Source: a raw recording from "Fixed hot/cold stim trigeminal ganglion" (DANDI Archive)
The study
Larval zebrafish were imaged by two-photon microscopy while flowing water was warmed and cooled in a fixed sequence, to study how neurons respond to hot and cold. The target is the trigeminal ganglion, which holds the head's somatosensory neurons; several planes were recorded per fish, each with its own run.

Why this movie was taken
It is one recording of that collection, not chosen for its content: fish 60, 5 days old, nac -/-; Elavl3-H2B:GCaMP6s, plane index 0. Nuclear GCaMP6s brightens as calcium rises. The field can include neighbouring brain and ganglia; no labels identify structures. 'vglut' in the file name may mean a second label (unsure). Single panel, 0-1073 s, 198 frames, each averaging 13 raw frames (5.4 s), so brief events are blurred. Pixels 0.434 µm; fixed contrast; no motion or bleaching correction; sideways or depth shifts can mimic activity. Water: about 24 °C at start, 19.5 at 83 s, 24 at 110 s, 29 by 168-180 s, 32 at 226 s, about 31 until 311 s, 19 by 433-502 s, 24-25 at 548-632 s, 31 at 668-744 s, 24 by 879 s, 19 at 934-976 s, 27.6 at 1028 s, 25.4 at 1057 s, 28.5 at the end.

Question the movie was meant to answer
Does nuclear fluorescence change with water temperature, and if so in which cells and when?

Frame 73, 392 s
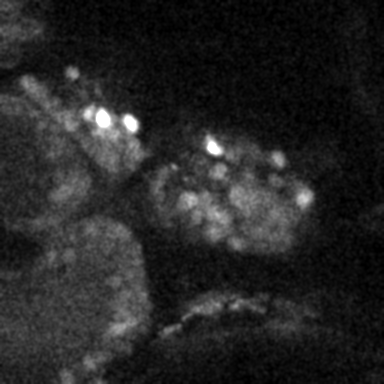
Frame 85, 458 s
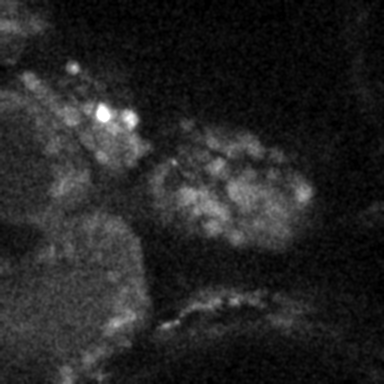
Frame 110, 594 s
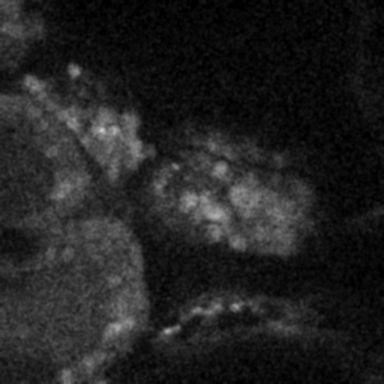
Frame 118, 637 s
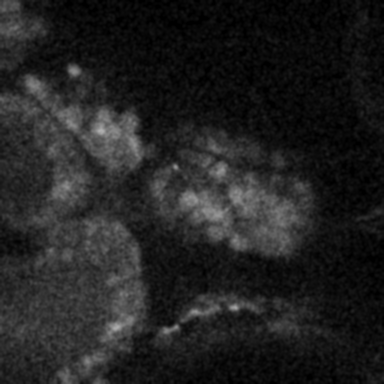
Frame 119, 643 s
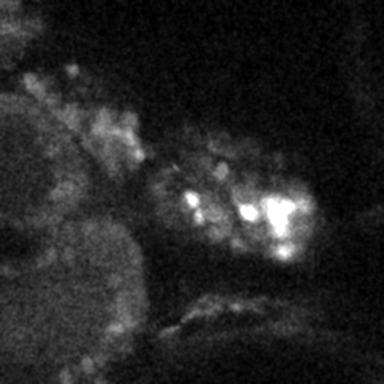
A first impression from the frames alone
Two adjacent cold cells swap leadership with the starting temperature. Seen: cooling from 31 °C brightens the protruding nucleus first (bright at 365 s while its neighbour is not), and it is the one that brightens alone at 822 s in the 31 to 24 °C descent. On cooling from 24 °C the neighbour is brighter at 915 s, and it outlasts the protruding cell in the cold at 458 and 490 s. Inference: the protruding cell may be a phasic detector of cooling over warmer temperatures, while its neighbour is a slower-adapting detector of colder water. That would split dynamic and static cold between touching cells; adaptation history is the main alternative.

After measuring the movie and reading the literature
Two nearby cold cells adapt at different speeds
In one fish larva, a cold-responsive nucleus brightens about 12 seconds before its near neighbour when water cools from 31 °C, but in two coolings from 24 °C they tied once and the neighbour led by about one frame once, so their order depends on recent temperature.

The main limits come first. The swap rests on one pair, only 1 of 2 coolings from 24 °C shows a reversal, and 0 of 5 other movies repeat it. Start temperature, cooling speed and trial order are confounded, and the test needed, crossed starts and speeds in random order, cannot be run here.

What is seen is still clear in part. Two nuclei in the smaller ganglion of fish 60, about 12 µm apart and not touching, stay identifiable throughout. In 2 of 2 coolings from 31 °C the protruding nucleus leads by about 12-14 s; in the slower one its neighbour barely responds. In the first cooling from 24 °C they tie. In the second the neighbour leads by about one 5.4 s frame, a sign that depends on which baseline is used. A warm-responsive nucleus lies just below the neighbour and could hide its onset, but three corrections keep the order. Averaging blurs the one-frame result; it could not produce the 12 s lead. The display range clips the neighbour and exaggerates its plateau.

The protruding cell behaves like a sensor of cooling relative to recent temperature. It fires about 3 °C below each start, fades while slow cooling continues, and an adapting model predicts held-out halves better than a static one (0.72 and 0.92 against 0.45 and 0.27). The neighbour is less certain. It is history-dependent, bright at 24.5 °C after warmth but at baseline at 22 °C in the first cooling, and it fades in constant cold. Yet a static model predicts its second half better than an adapting one, while the reverse holds in the other direction. So a purely static cold detector does not fit well, but an absolute-temperature component may be real. Its greater persistence is seen in 2 of 2 holds, without a trustworthy time constant.

Among three other cold cells compared with the protruding one in this movie, the neighbour and one large-ganglion cell reverse order in the last cooling; a third cell does not. A pair in fish 83 that first looked similar fails on the warm start.

Cold receptors with dynamic and static responses and adaptation are known in mammals, and the nearest paper opened pairs a transient with a steady-temperature cold neuron in one ant sensillum. What is left as new is the zebrafish setting and the start-dependent order in one pair. The mechanism (channel, spike adaptation, calcium handling, skin site) is untested.

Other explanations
1. First reader's split, phasic P and static cold detector N (~0.2). For: N outlasts P in 2 of 2 holds; mixed beats pure adaptation in N; a static N wins one of two cross-validation directions. Against: N's firing temperature shifts ~5-6 °C with start, N stays weak at 25.5 °C in the slower descent though bright there in the fast one, and it fades in constant cold.

2. Order or fatigue effects: cooling 4 follows P's strong response in cooling 3, so P may be depressed and N look early (~0.12). For: the cooling-4 sign depends on baseline, and undisturbed cooling 1 is a tie. Against: it does not explain P's lead from 31 °C.

3. Gain, clipping or calcium-decay differences (~0.06). For: N is capped; fitted decay is P 21 s, N 7-9 s. Against: a single gain difference cannot give both +12 s and a tie.

4. Different skin sites, so different thermal delay or flow (~0.05). Untested; receptive fields unknown. A fixed delay alone would not change between starts.

5. Drift, depth change or bleed (~0.02). For: shifts of up to ~6 px vary with temperature. Against: stable tracked nuclei, order kept after three bleed controls. Depth was not corrected.

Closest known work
Nearest: PMC4558426 (opened): one ant sensillum holds a transient-temperature cold neuron that adapts to the steady level and a steady-temperature neuron with a narrow range. Same: neighbouring cold cells taking different temperature parameters. Different: insect spikes; no start-temperature reversal in the passages read; here N is not shown to be static.

PMC4591370 (opened): mouse corneal cold endings with dynamic and static responses; TRPM8 desensitisation model with hysteresis and rate dependence. Same: history-dependent cold response. Different: mammal, single endings, no pair. It cites Fujita 2013 on ambient temperature shifting the TRPM8 threshold; that paper was not opened.

PMC1087877 (opened): review of low- and high-threshold cold neurons and adaptation of cold receptors.

PMC10624821 (opened): fly work citing persistent absolute-temperature and transient cooling responses in cold receptors.

Left as new: only the zebrafish setting and a start-temperature-dependent order in one pair. No zebrafish trigeminal report of it was found.

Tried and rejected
- Fixed-threshold sensor for P: rejected in both full and held-out fits. For N: not rejected, the two cross-validation directions disagree.
- Bleed from the warm cell under N: coefficient ~0.17, order survives correction.
- Different nuclei drifting into place: tracked positions stable.
- Fish 83 pair as a repeat: rejected, no P-like lead from 32 °C after noise resampling.
- Order-swap counts over automatically picked cells: contain duplicate picks of one nucleus, other regions and noisy onsets, so not used as evidence. For the record, the strict criterion gave 0 of 24 pairs in the main movie and 3 of 29 in fish 83.
- 'Touching cells': rejected, ~12 µm apart with a gap.
- Time constant of N: not measurable, because of clipping and unstable fits.

Data processing: averaging 13 raw frames (5.4 s) limits the cooling-1 tie and cooling-4 lead to about one frame; it cannot create the 12 s lead from 31 °C. The fixed display range clips N and exaggerates its plateau. Gamma was inverted. One plane is shown, so depth shifts were not corrected; the whole run was used, with no excerpting.

